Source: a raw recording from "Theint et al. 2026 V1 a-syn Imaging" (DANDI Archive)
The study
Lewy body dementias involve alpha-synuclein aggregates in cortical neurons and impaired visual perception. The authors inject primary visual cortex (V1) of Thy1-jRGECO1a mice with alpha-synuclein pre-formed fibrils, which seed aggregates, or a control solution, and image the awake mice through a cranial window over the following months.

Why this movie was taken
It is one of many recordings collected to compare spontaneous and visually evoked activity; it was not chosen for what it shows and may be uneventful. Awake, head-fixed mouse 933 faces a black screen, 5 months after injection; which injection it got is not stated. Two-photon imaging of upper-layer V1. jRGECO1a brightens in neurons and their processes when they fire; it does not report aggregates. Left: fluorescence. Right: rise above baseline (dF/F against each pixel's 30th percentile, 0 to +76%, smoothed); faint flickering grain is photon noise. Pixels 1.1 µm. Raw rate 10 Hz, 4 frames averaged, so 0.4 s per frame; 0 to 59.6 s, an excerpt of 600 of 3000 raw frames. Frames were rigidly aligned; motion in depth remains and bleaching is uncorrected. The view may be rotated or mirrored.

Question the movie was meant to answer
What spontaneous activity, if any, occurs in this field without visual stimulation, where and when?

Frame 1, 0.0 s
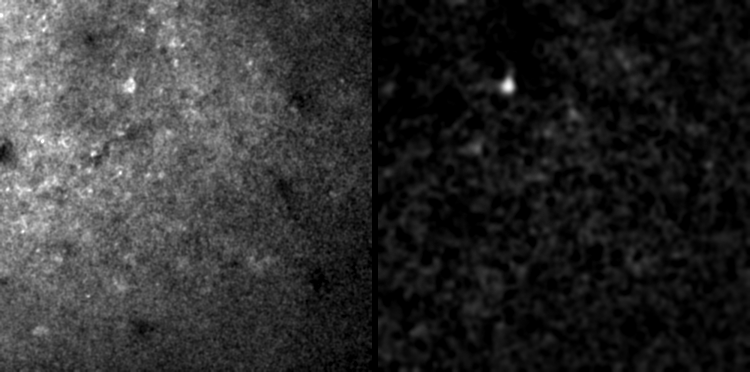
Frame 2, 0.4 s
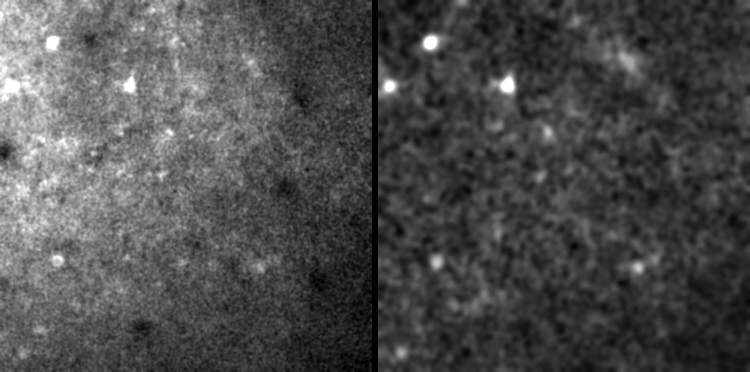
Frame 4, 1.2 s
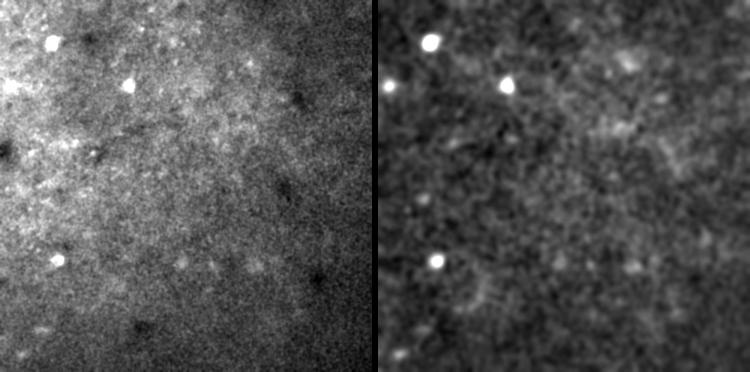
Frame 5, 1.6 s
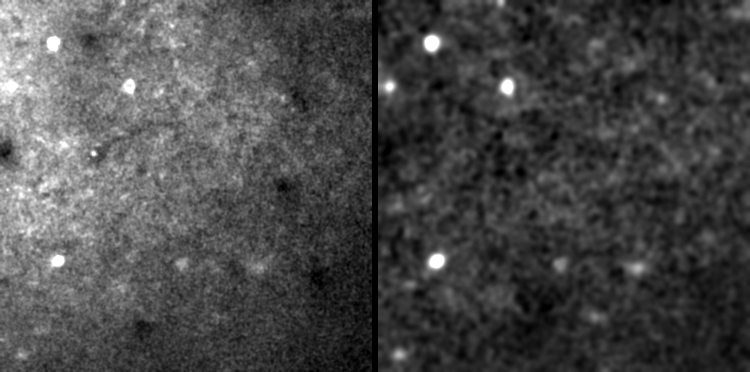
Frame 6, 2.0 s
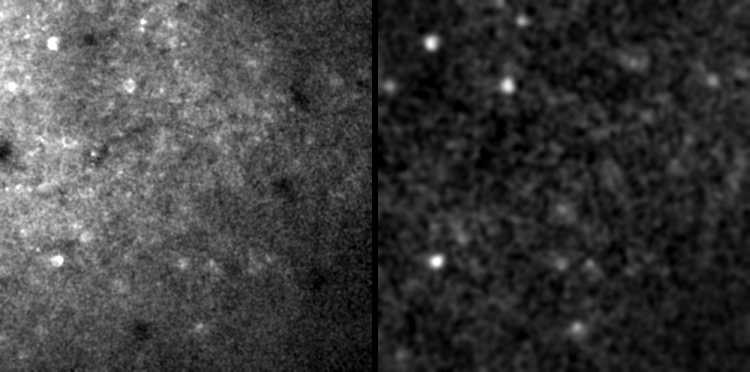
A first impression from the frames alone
Volley members sit within about one soma width of sources that fire at other times. The sheets show three such pairs. (1) The strongest soma joins the volleys, while a source just beside it fires at 58.8 s when that soma is at baseline. (2) The ring-like neuron fires in volleys, while a soma-sized source offset from it lights at 6.8, 15.2 and 27.2 s without it. (3) A patch toward the dimmer half is raised at 0.4, 14.4, 33.6-34.4 and weakly at 54.4 s, while a neighbour a short distance away fires at 30.4 and 57.6 s, outside the volleys. The notes treat these as separate events and do not connect them. Cortical cells are known to differ widely in coupling to the population. Inference: adjacent cells here may belong to different input groups, so volleys are not explained by local spread or local neuropil contamination. Some sources could be dendrites and not somata.

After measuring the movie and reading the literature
Neighbouring visual cortex neurons keep different company
In resting mouse visual cortex, two of three examined cells that brighten in brief group bursts sit about one to one and a half cell widths from a cell that brightens only at other times, and such mixed pairs are about as common as random mixing predicts.

The claim beyond the pictures, that neighbours have different inputs, is untested: it needs the rest of the recording, a depth stack and a measure of input, and none was available.

What is seen is that a few sources in this awake mouse's superficial visual cortex brighten together. Leaving out all six sources under discussion, the other 55 confirm one strong volley (0.8-2.4 s) and support a second (33.6-35.2 s). The events at 14.4, 48.4 and 54.4 s involve only a small group.

Two of three pairs hold. The bright soma at (53,42) follows the rest of the field (r=0.72); a compact source 21 um away does not (r=-0.06) and fires once, at 57.6-59.2 s. The patch at (251,63) follows the field (0.61); a cell 16 um away does not (-0.04) and fires at 29.2-30.8 and 57.6-58.4 s. The patch is streaked and may be dendrite. In the third pair, 13 um apart, the neighbour is weak, blends with its partner, and fires in the 34.8 s volley as well as outside; only one of the reader's three times survives deblending.

The processing is unlikely to have made the two clean pairs. Both partners are visible in the fluorescence panel as well as the baseline-divided one. Rigid alignment leaves no measurable shift at those moments, by a test that recovers imposed shifts. Averaging four raw frames blurs timing within 0.4 s, but the events are seconds apart. The excerpt matters most: it shows a fifth of the recording, hence one or two neighbour events each, and partners might fire together elsewhere. Single-plane imaging cannot say that all are somata.

Are such pairs special? Six of 19 close pairs mix high and low coupling, against 5.5 by chance. The result holds across nine thresholds, and the test detects planted strong clusters. Correlation is flat with distance. One subset leans the other way: among the brightest sources, 5 of 9 close pairs are mixed against 2.8 expected. All five other movies have such pairs at about chance, under loose thresholds.

So two pairs, one of them possibly involving dendrite, argue against optical spill over 16-21 um for those sources. They do not exclude cell-selective local spread. Random intermixing of strongly and weakly coupled pyramidal cells in awake mouse V1 is already reported (PMC6557841). The source preprint could not be opened, and the injection is unknown, so no disease reading is possible. Real in part, and ordinary.

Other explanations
1. Neighbours belong to different input groups (the reader's reading): about 0.1. For: clean dissociation in 2 of 3 pairs, stable coupling (r=0.79), hint of excess in bright pairs (5 against 2.8). Against: chance-level pairing overall, 1-2 neighbour events, no input measured.

2. One structure displaced in plane: about 0.02 for pairs 1 and 3. Against: 0 px shift at the events, with imposed-shift controls. For pair 2, optical blending is certain to some degree, and two compartments of one cell remain possible, about 0.15.

3. Depth motion: about 0.03 for the B1 and B3 events. For: depth is uncorrected. Against: normal template correlation there. Template correlation does fall in the two larger volleys, so depth movement or a true diffuse rise may contribute to their haze.

4. A3 is dendrite or neuropil: about 0.5. For: oblique streak, and a surround rise of 0.34-0.41. Against: compact 10.6 um core. If true, only 1 of 3 pairs is a clean soma-like pair.

5. Fibril effect: cannot be tested; injection unknown and no aggregate channel.

The probabilities are for separate questions and need not sum to 1.

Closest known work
Nearest: PMC6557841 (passages opened). Same area and superficial layers, awake mice, two-photon, spontaneous activity. It reports pyramidal cells ranging from soloists to choristers, no apparent fine-scale clustering, and salt-and-pepper topology. Different: GCaMP6s, no fibril or control injection, many fields, and a monotonic fall of correlation with distance that I do not resolve. Left as new: only that 2 example pairs are seen with jRGECO1a in an injected mouse, which is no new principle.

PMC13171287 (passages opened): diverse population coupling in macaque V1 and V4, citing Okun 2015, which was not opened; electrophysiology.

PMC8643497 (passages opened): correlation raised during whisking after striatal fibrils, in somatosensory cortex; no near-pair dissociation in the passages read.

PMC4974656 (abstract only): weak spatial clustering of evoked tuning in mouse V1.

PMC9633707 (abstract only): intermixed tuning with 20 um clusters in whisker cortex.

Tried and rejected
In-plane motion: rejected with imposed-shift controls. Enrichment of discordant near pairs: not found in 9 threshold choices, P=0.34-0.63; the bright-only subset leans the other way (5 against 2.8 of 9). The five-volley description: only 2 of 5 windows stand out when the pair members are left out, so my windows are kept as times and not as five field-wide volleys. In 12 shuffle tests across movies, one reached P=0.041 (mouse 973, 20 px), with 0.16 at 25 px; two lower-tail values in mouse 342 were 0.19 and 0.28; none is taken as real. B1's low window score (shift fraction 0.013) is not taken as suppression: a surround that brightens is subtracted, and the leave-out correlation shows no suppression (-0.06, lower-tail fraction 0.30). One registration attempt failed with a software error and was redone. Source paper unavailable.

